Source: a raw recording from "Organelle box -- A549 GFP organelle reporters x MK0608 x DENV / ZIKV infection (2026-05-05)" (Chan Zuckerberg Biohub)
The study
Live A549 human lung adenocarcinoma cells carrying one GFP organelle marker and one mCherry virus reporter are imaged with or without dengue or Zika infection, with MK-0608 (an inhibitor of viral genome replication) or its solvent DMSO.

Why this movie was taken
It is one of 16 fields of well D2, uninfected with DMSO, a vehicle control; the other listed condition is uninfected with 30 µM MK-0608 (well D3). It was not chosen for what it shows and may be uneventful. Top left: GFP-G3BP1, a stress granule marker (maximum projection, perhaps not the cells' whole depth). Top right: label-free phase, one plane. Bottom left: mCherry pAL40, a DENV infection sensor; from general knowledge, such sensors are anchored in the endoplasmic reticulum and enter the nucleus when cut by viral protease. Bottom right: merge, GFP green, mCherry magenta. Spinning-disk confocal, 0.353 µm per pixel. Only 4 frames, at 0, 6, 12 and 18 h after the first; cells can move, divide or detach unseen between them. Gamma 0.7, fixed contrast; bright parts can saturate. No bleaching, drift or focus correction was added. Fields may overlap and are not independent replicates.

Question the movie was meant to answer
Without virus and with vehicle only, how do the distributions of G3BP1 and the sensor, and the cells' shape and number, compare across the four time points?

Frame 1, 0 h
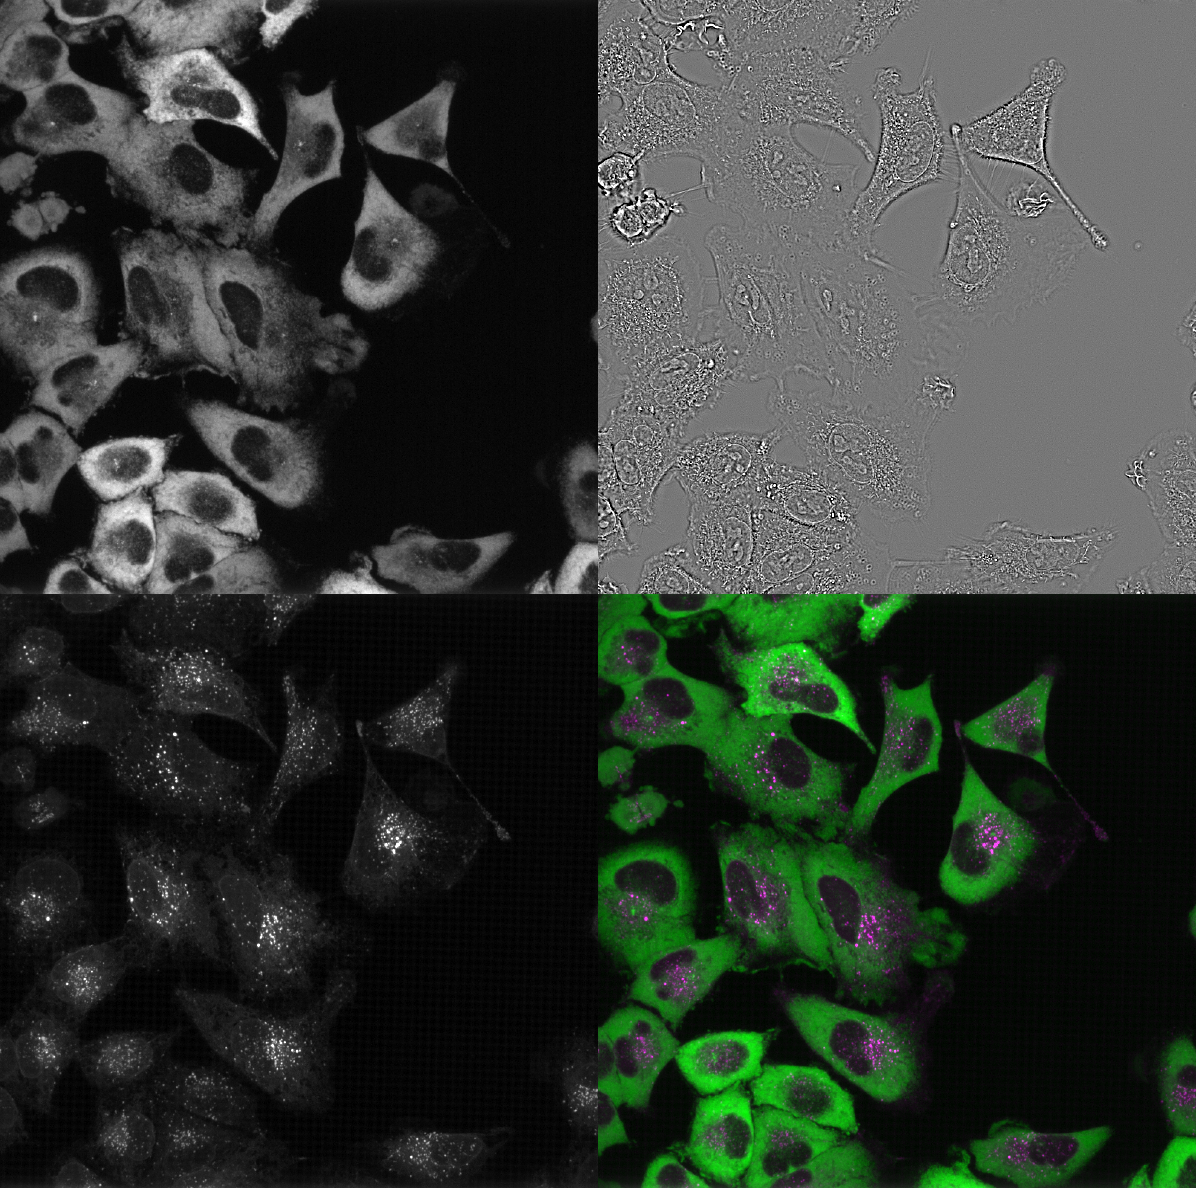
These A549 cells are sitting in an unstressed, uninfected baseline, with G3BP1 dispersed and no accumulation of the virus sensor in the nucleus. G3BP1 is an RNA-binding protein that normally stays soluble in the cytoplasm. When stress stalls translation and releases mRNA from ribosomes, it condenses with that RNA into stress granules. Here it fills the cytoplasm smoothly and is largely excluded from the nuclei. Many cells hold one or two small bright dots beside the nucleus, often amid the sensor puncta, too few per cell and too consistently placed to suggest a stress granule response. Its level differs between neighbours, probably through unequal expression and cell thickness.

The sensor should move into the nucleus if dengue protease cuts it. A faint lacy network and thin nuclear rims show an ER and envelope pool, but the brightest signal is in puncta clustered beside nuclei. These may be lysosomes, where mCherry stays fluorescent in other cells (PMC3931630), though no marker confirms it. Nuclei carry a dim, even haze, no weaker than in the thin cytoplasm around them. Without virus this is the reporter's baseline, perhaps uncleaved sensor above and below the nucleus, slight leakage or background.

The cells form a loose epithelial island over about half the field. Cells at its edge are spread or elongated, some with long processes, consistent with migration. At the left, two abutting, blebbing round cells, each about 12 µm across, share a flat interface beside which sensor puncta gather; they have probably just divided, although dying cells can also bleb. Another rounded cell there is less clear, and a few textured bodies look like remnants.

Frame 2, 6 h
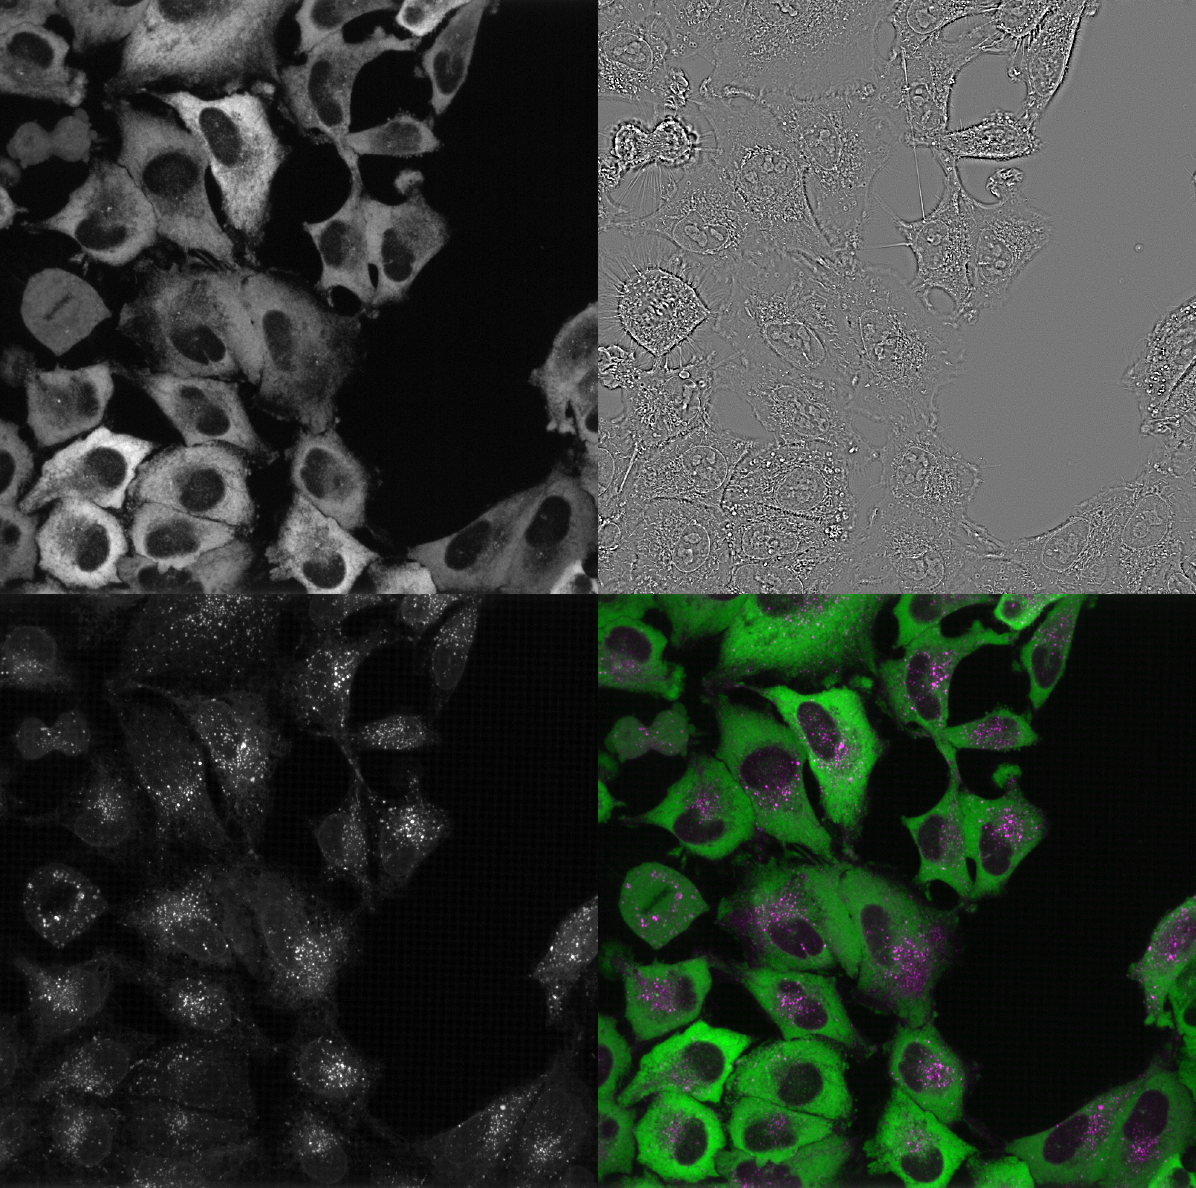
These A549 cells are still cycling and moving under DMSO, without condensing G3BP1. At the left of the island, one cell has rounded into metaphase: its aligned chromosomes form a dark bar about 12 µm long in the G3BP1 signal, and retraction fibres still tether it to the substrate. It probably comes from the large spread cell seen there earlier. With its nuclear envelope broken down, G3BP1 spreads evenly up to the chromosomes, and the sensor puncta lie in a peripheral ring, probably because the spindle excludes these vesicles. Above it, a second cell is in cytokinesis: two equal lobes, each about 15 µm across, are joined by a furrow narrowed to about 8 µm. Small blebs cover their outer ends, retraction fibres fan from the furrow, and many sensor puncta gather around the bridge.

The blebbing round pair seen at 0 h is no longer there, and a flat cell lies close to its place. Cells at the free edge have rearranged and lost several long tails, and others now show at the far side of the gap. About 38 cells or parts of cells are in view, against about 33 before, though division and migration into the field cannot be separated. Interphase cells keep dispersed G3BP1 with only isolated dots, and the dim haze in their nuclei has not risen. That supports an unstressed baseline with no sign of sensor cleavage.

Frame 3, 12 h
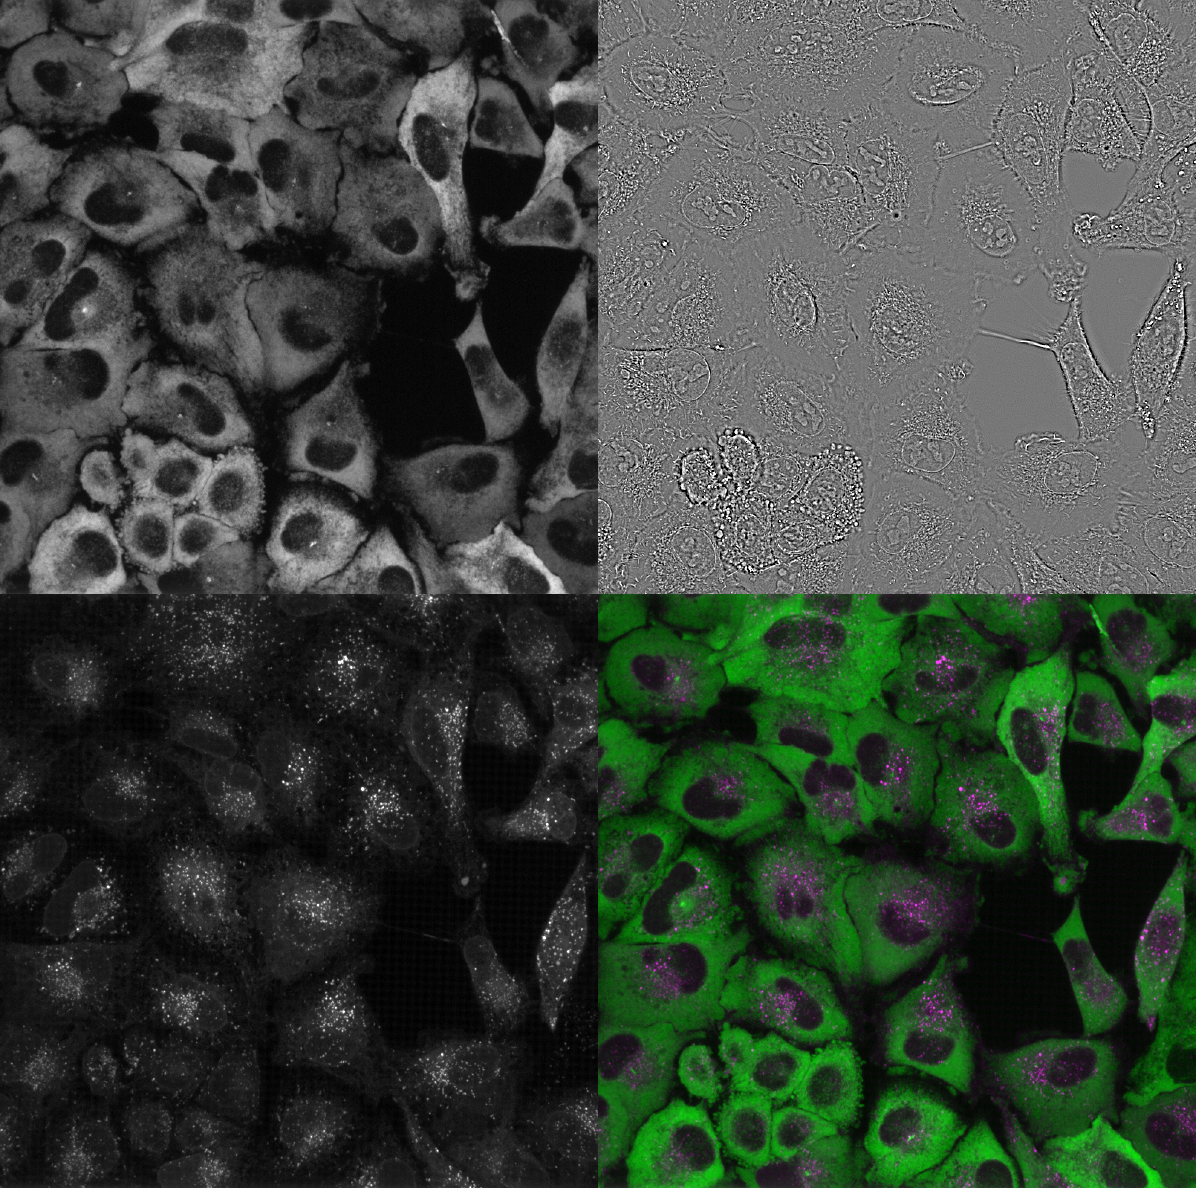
The uninjured but loosely packed A549 cells are closing their island into a near-confluent sheet. Flattened cells now occupy much of the substrate open at 6 h, raising cover from about two thirds of the field to nearly nine tenths and leaving only pockets beside a few elongated cells. About 46 cells are in view. Spreading, migration from outside the field and division probably all contribute. The metaphase cell and the dividing pair are gone. Two flat cells lie side by side near the metaphase cell's place, a plausible daughter pair, though daughters cannot be traced across six hours.

At the lower left, where four cells with bright G3BP1 lay at 6 h, there are now seven: one large and spread, and six small. That fits three of them having divided, and where nuclei can be outlined the small cells' are roughly 140 µm², against about 220 µm² before. Two of the six are round, knobbly and face each other, like daughters just out of cytokinesis, and others have blebbed edges. Blebbing during mitotic exit and respreading is the likeliest cause; contraction or early death is less likely because the nuclei that can be seen clearly look intact and G3BP1 stays dispersed.

Isolated G3BP1 dots or short rods beside nuclei remain too sparse for a stress granule response, and one bright line lies along a cell margin, probably a folded or thickened edge. The sensor stays mainly in puncta beside nuclei, some of them ringing a G3BP1 dot, and nuclei keep the same dim haze and thin rims.

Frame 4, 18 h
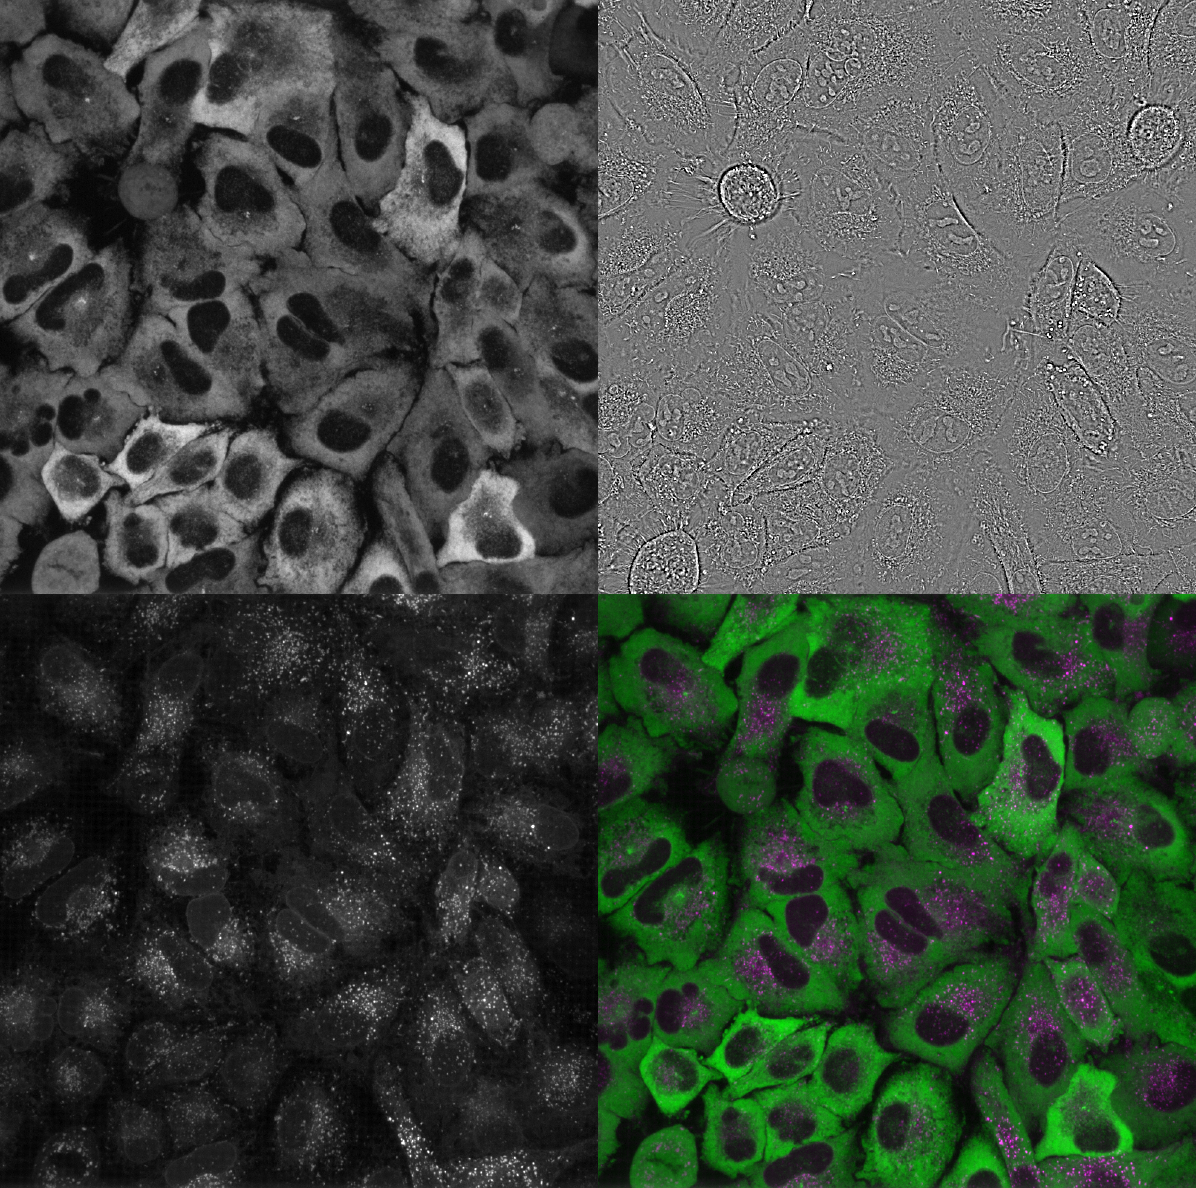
These A549 cells have closed the pockets of bare substrate on the right, leaving mainly narrow seams, and they keep dividing at near-confluence, with about 55 cells or parts of cells in view. Three cells have rounded up: two toward the top and one at the lower left. G3BP1 fills all three without a dark nucleus, consistent with mitosis after envelope breakdown. In the lower-left one, an irregular, branched dark band marks chromosomes not in a single straight plate, in prometaphase or perhaps on a multipolar spindle, and sensor puncta surround it as in the 6 h metaphase cell. A second, ringed by retraction fibres, has faint dark specks at its centre with puncta on either side. The third shows no chromosome outline, so its stage is unclear.

The six compact, blebbed cells at the lower left have flattened into six angular cells with smoother edges and intact nuclei, as daughters respreading after division would. The lower-left mitotic cell lies close to where their large, spread, bright neighbour sat, so that cell has probably now entered mitosis in turn. Two cells nearby have nuclei split into several round lobes. Lobed nuclei were present from the start, so this probably reflects faulty chromosome segregation common in cancer lines rather than an effect of time in DMSO.

G3BP1 still forms only sparse dots. Faint sensor outlines around nuclei and a lacy cytoplasmic signal support an envelope and ER pool, and the dim haze in interphase nuclei is unchanged since 0 h: no sign of stress granules or sensor cleavage through 18 h.

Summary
These uninfected A549 cells spread, moved and divided under DMSO while both reporters stayed near baseline. G3BP1 normally stays soluble in the cytoplasm and condenses with mRNA when stress stalls translation. It remains dispersed in all four frames, at a steady median level across the cell area, with only sparse dots or short rods. The sensor, expected to enter nuclei if viral protease cuts it, stays mainly in puncta beside nuclei, with a fainter ER and envelope pool and a dim, unchanging nuclear haze.

At 0 h the cells form a loose island over about half the field, those at its edge are spread or elongated with long tails, and one blebbing pair has probably just divided. By 6 h the edge has rearranged, one cell is in metaphase, with G3BP1 reaching its chromosomes and sensor puncta pushed to the periphery, and another is in cytokinesis. At 12 h flattened cells cover much of the open substrate, and three of the four bright cells at the lower left appear to have divided into six small, partly blebbed ones. By 18 h the sheet is nearly confluent, those six have respread, and three rounded cells are probably in mitosis. Spreading, division and immigration could all have filled the gaps, and six-hour intervals cannot separate them.

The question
The movie answers this partly. All four frames clearly show diffuse cytoplasmic G3BP1 without a stress granule response; G3BP1 enters the chromosome region only in rounded cells, as expected in mitosis. Interphase nuclei show no rise in sensor over 18 h, but their dim baseline signal, no weaker than in the thin cytoplasm around them, limits detection of weak entry. Cells change from spread or tailed at the free edge (0 and 6 h) to mostly broad, closely packed ones (12 and 18 h). Their number, counting those cut by the field edge, rises from about 33 to 38, 46 and 55. That 1.7-fold gain is close to what division alone would give at the 21 h between divisions reported for A549 (PMC4964947), so immigration is possible but not required. Brief stress between frames and small intensity changes remain unresolved. Another field of this well and one MK-0608 field, also uninfected, look alike in both reporters, but without an untreated control they cannot show that DMSO has no effect.

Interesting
1. Sensor puncta outshine the fainter ER network and nuclear rims in every frame, and do so in the other two fields too, so this belongs to the reporter line rather than to DMSO. Lysosomal delivery, perhaps through ER turnover, could leave mCherry that resists degradation. The pattern is clear, its identity a moderate-confidence guess. Test with LAMP1 and ER markers, and by blocking autophagy or lysosomal acidification.

2. The lower-left group with bright G3BP1 goes from four cells at 6 h to seven at 12 h, six of them small and partly blebbed; at 18 h six respread cells and a mitotic one occupy that area. Three near-synchronous divisions would explain the number, the smaller nuclei and the blebbing, and shared brightness may reflect a common clone. Confidence is moderate for division and low for lineage. Image every few minutes with a nuclear marker and caspase reporter.

3. Many cells carry one or two G3BP1 dots or a rod beside the nucleus, and in the clearest cells the sensor puncta ring it. That is where a centrosome would sit, and in the 6 h metaphase cell a dot lies about 9 µm from the middle of the chromosome plate, roughly where a spindle pole would be. It could be signal at the centrosome or cilium, a small condensate or a reporter aggregate. The structures are visible, but their identity is speculative. Stain for poly(A) RNA, endogenous G3BP1, γ-tubulin and ARL13B, and test whether cycloheximide dissolves them.

